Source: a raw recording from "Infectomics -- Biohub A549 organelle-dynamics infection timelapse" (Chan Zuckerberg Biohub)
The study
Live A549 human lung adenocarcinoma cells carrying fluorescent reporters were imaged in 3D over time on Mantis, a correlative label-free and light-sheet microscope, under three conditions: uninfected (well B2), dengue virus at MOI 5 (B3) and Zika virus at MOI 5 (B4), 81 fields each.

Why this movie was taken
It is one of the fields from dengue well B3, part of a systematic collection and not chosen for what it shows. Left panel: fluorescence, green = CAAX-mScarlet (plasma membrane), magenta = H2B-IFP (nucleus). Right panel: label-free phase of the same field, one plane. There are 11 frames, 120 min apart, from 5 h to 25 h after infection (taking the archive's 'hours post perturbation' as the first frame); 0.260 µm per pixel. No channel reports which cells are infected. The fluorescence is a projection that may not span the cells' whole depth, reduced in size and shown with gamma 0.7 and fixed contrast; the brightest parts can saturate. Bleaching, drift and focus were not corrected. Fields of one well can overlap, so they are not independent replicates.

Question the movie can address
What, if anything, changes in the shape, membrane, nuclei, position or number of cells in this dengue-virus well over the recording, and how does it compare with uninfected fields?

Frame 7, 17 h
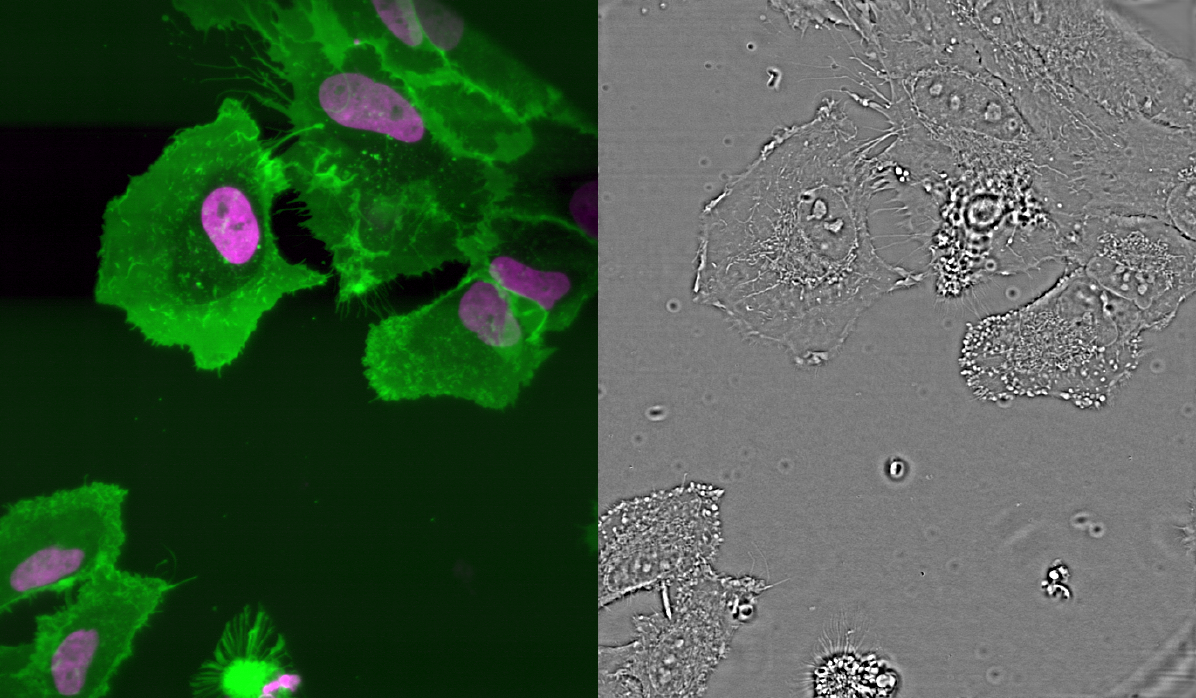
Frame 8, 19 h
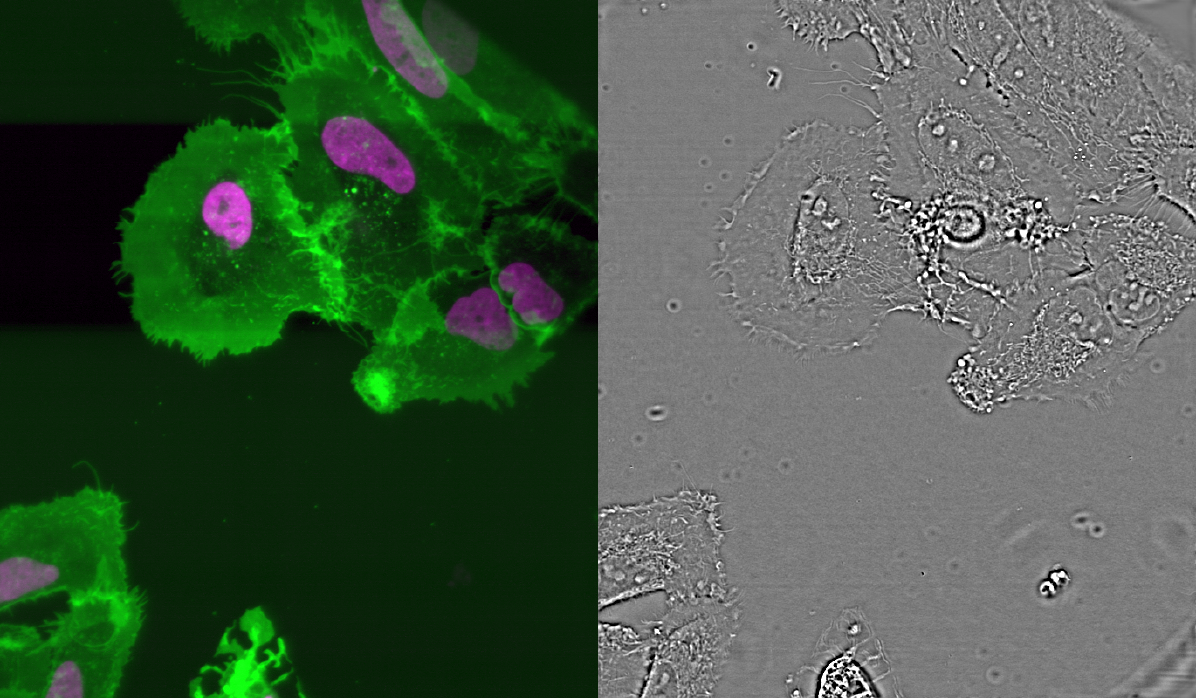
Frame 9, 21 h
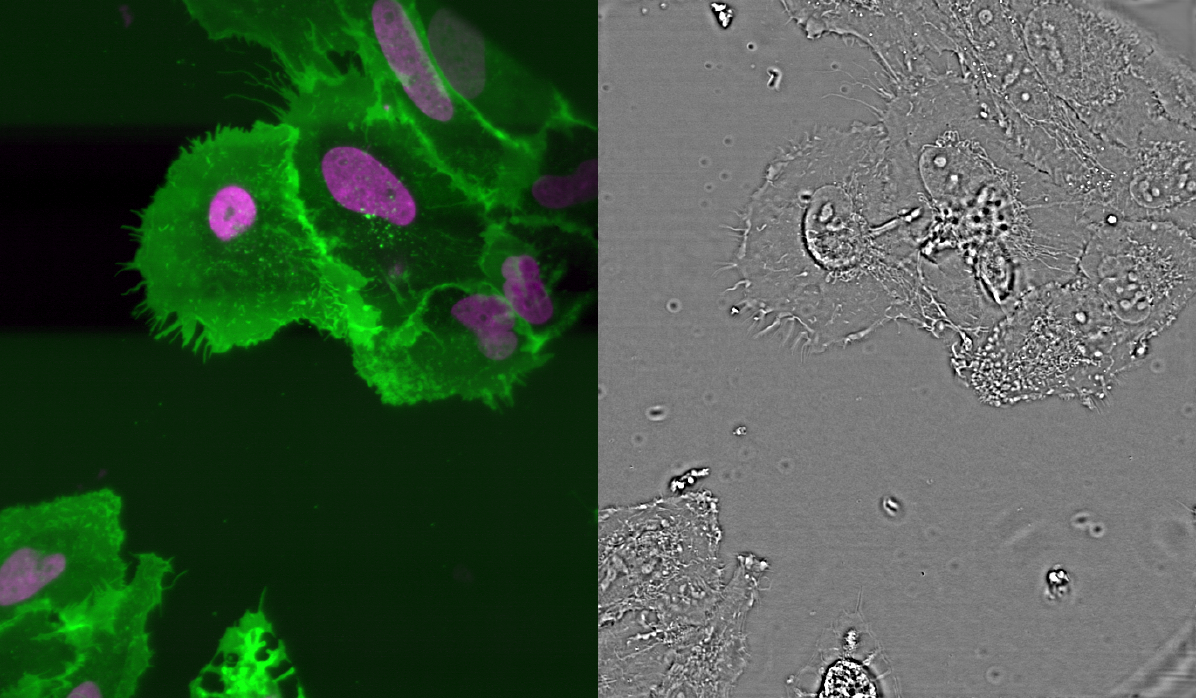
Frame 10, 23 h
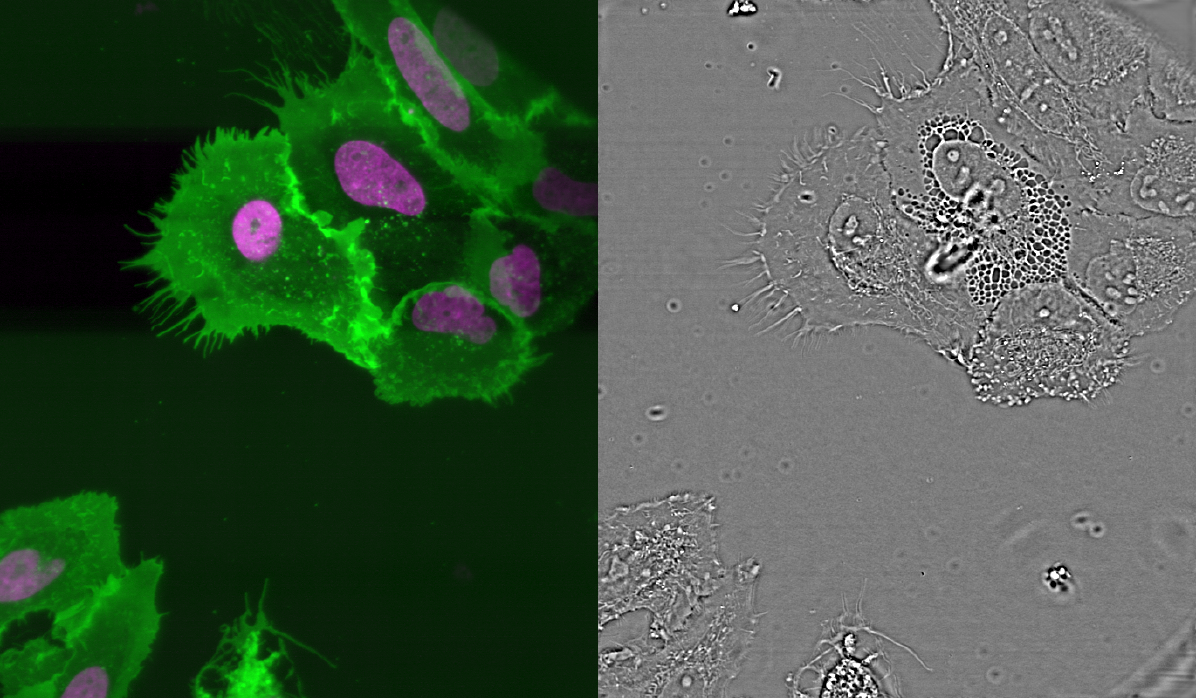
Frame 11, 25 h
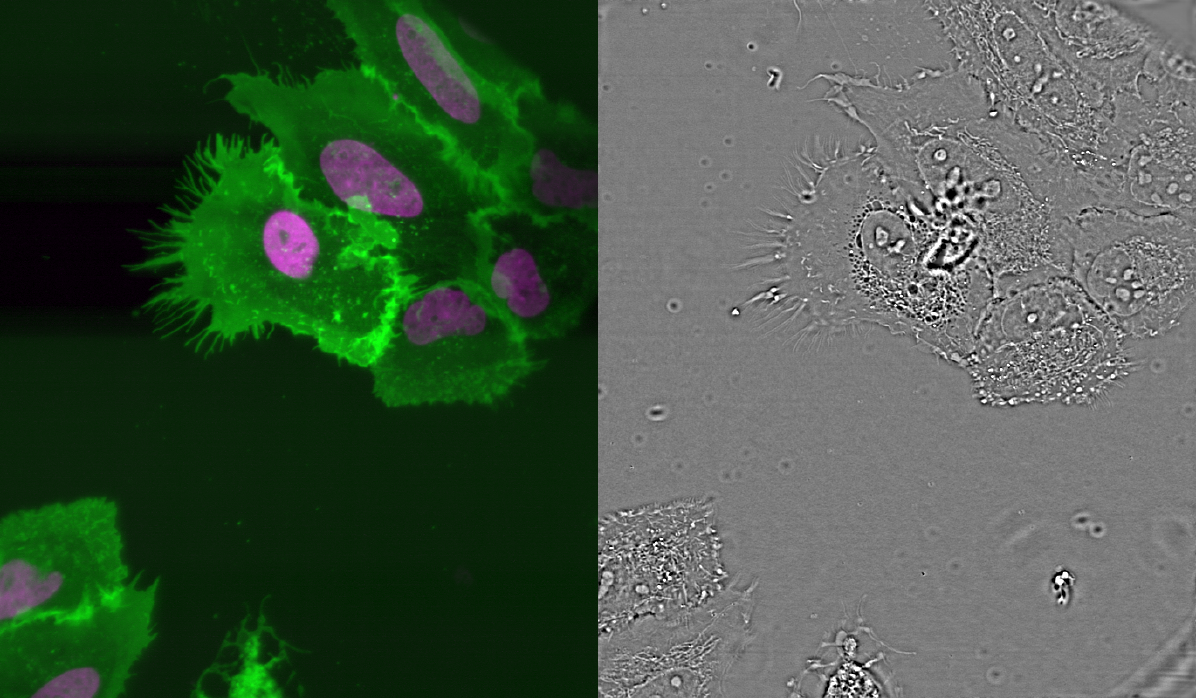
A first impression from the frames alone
Whole-cell vacuolation fills and largely clears within about four hours without killing the cell. Phase shows a few dark-centred vesicles at 21 h, closely packed polygonal compartments through much of the cytoplasm at 23 h, and mostly granular cytoplasm at 25 h. The nucleus and nucleoli stay intact and the cell stays attached. CAAX-mScarlet does not outline the compartments. Flaviviruses can cause ER-derived vacuoles, but those are usually discussed as a step toward death. Fast clearing in a living cell fits endolysosomal or osmotic swelling better. The notes report the same timing in another field of this well and none in three uninfected fields, so a well-wide trigger or a narrow post-infection window is possible.

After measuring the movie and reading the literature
Cells in dengue well fill with vacuoles, recover
Late in a dengue-exposed culture, five scattered lung cells in three fields filled with dark compartments around an intact nucleus, and all three that were filmed two hours later looked normal again in the plane shown and were still attached.

Not testable here, and needed for any claim about cause: infection state of each cell, organelle identity, vacuoles at other depths, and replicate wells. What follows is what was seen.

At 23 h the large cell beside the first corpse is packed with dark, thin-walled, polygonal compartments against its nuclear envelope; at 21 h its cytoplasm was ordinary, and at 25 h it is again in the plane shown. In a corpse-free window dark compartments number 9, 76 and 15. Nucleus, nucleoli and spreading persist. Neighbours stay sharp and a static patch neither moves nor blurs, so focus or drift did not make the pattern. It lies in a single phase plane, so projection did not make it either, though one plane may overstate clearing. The 21 h vesicles are probably corpse debris.

The first reader missed the sequel: as this cell clears, its left neighbour, touching the same corpse, is vacuolated at 25 h, by a modest measure (55 to 85 µm²).

Two other dengue fields show it: two cells at 23 h, both clear at 25 h, in B3_007003, and one at 25 h in B3_004006. That is 5 cells in 3 of 3 dengue fields; 3 of 3 with a later frame cleared, and 2 have none. It was not seen in 2 uninfected fields or 1 Zika field. The automatic count does not separate B3_007003 from controls, so those cells rest on the eye and local windows. Leaving out the main movie, picked for the event, 2 fields against 2 cannot establish a dengue effect. I put dengue as cause at about 50%. A simple well-wide shock fits poorly, since most cells are spared and adjacent cells are a frame apart.

The organelle is inferred. Fast clearing does not single out endolysosomes. Angular, shared-wall compartments along the nuclear envelope, and irregular lacunae in one cell, lean me slightly to dilated ER (50%) over endolysosomes (35%). CAAX shows no rings; lumens are slightly dim in 4 of 5 cells. A trigger from dying neighbours is incomplete: one vacuolated cell has no corpse beside it, and corpse neighbours elsewhere are unaffected.

The record mentions no vacuoles. The nearest paper opened is BK polyomavirus, with transient endolysosomal vacuoles, a late wave around lysed cells. Zika vacuolation is read as paraptosis-like death; dengue ER time-lapse reports expansion. What remains new is filling and clearing within about 4 h in dengue-exposed A549 cells. The main Zika vacuolation paper was not opened.

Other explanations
Organelle and trigger rivals overlap, so the percentages are not meant to add to 100.

1. Endolysosomal swelling (about 35% as organelle; the first reader's preference). For: reversible within hours in other systems (abstract), and corpse contact in several cells. Against: angular compartments hugging the nuclear envelope; one cell without a corpse. Test: LysoTracker or dextran; not possible here.

2. Transient plasma-membrane injury or calcium entry vesiculating the ER (about 25%). For: a pore-forming toxin gives ER vacuoles, with membrane repair within hours. Against: no calcium or dye-entry readout; no direct evidence of injury. Not tested.

3. Paraptosis-like vacuolation on the way to death (about 10%). For: described for Zika. Against: 3 of 3 followed cells cleared. Two cells have no later frame, and death after 25 h cannot be excluded.

4. Medium, temperature, osmotic or light disturbance near 23 h (about 20%). For: narrow window, one well, no medium log. Against: most cells in the frame are unaffected; A and B differ by a frame; cell A's nucleus does not swell at the peak. Partly for: B's nucleus grew 158 to 220 µm².

5. Focus, drift, projection or reconstruction artefact as the source of the pattern (under 3%). Against: checks. The pattern is in the single-plane phase image, so the fluorescence projection cannot make it. A single plane could, however, overstate clearing if vacuoles remain at other depths.

6. Chance: rare spontaneous vacuolation also present in uninfected wells (about 25%). Two control fields cannot exclude it.

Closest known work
Nearest opened: PMC11581322 (opened), BK polyomavirus in primary renal tubule cells. Same: transient vacuolation without gross damage, absent in mock, in a fraction of cells, with a late wave next to lysed cells. Differs: non-enveloped DNA virus, other cells, proven endolysosomal origin, some vacuolated cells died. Left as new: single A549 cells in a dengue-exposed well filling and clearing within about 4 h; cause and organelle untested.

PMC7508361 and PMC9555206 (both opened, passages only): Zika vacuolation linked to ER and read as paraptosis-like death. Same: flavivirus and vacuoles. Differs: other cells; no recovery of individual cells in the passages read.

PMC5470047, Monel et al. 2017 (not opened; known from the citation): Zika massive vacuolation and paraptosis-like death. Must be checked for transient vacuoles.

PMC9640912 (opened, passages only): dengue time-lapse of an ER marker in U2OS. Same: live dengue imaging over a similar time. Differs: reports ER expansion; no vacuole passage was returned.

PMC6669444 (opened, passages only): perfringolysin gives ER vacuoles. Differs: toxin; the recovery shown is of membrane integrity and actomyosin, not of vacuoles.

PMC8121593 (abstract only): vacuolation of monocytic phagocytes exposed to dengue. PMC10803372 (abstract only): rapid reversible endolysosomal vacuolation by a drug.

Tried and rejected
- Automatic blob count as a per-field discriminator: works for cell A at all three thresholds; B3_004006 reaches 51 at the strictest (controls 27, Zika 30) but not at the loosest (47 against 47 and 60); B3_007003 does not separate reliably. Rough cell edges and corpses also score.
- Local windows instead, dark area at 21, 23, 25 h: lower B3_007003 cell 46, 170, 56 µm²; upper cell 52, 87, 52; B3_004006 cell 48, 70, 222. The windows are fixed while cells move.
- The reader's 21 h early vesicles: rejected as probable corpse debris.
- Osmotic swelling by nuclear area: not supported for A, whose nucleus was larger after clearing than at the peak; B's nucleus did grow, so not decisive.
- Vacuole-like texture in uninfected B2_008003 at 23 h: zoomed, two retracting rough-edged cells with an isolated dark vesicle or two nearby, no packed compartments. The Zika field has small dark dots and corpses, no packed compartments.
- Corpse contact as a necessary trigger: rejected by the lower B3_007003 cell.
- Not run: blind scoring, the full phase stack, other wells, organelle and antigen markers (not available).

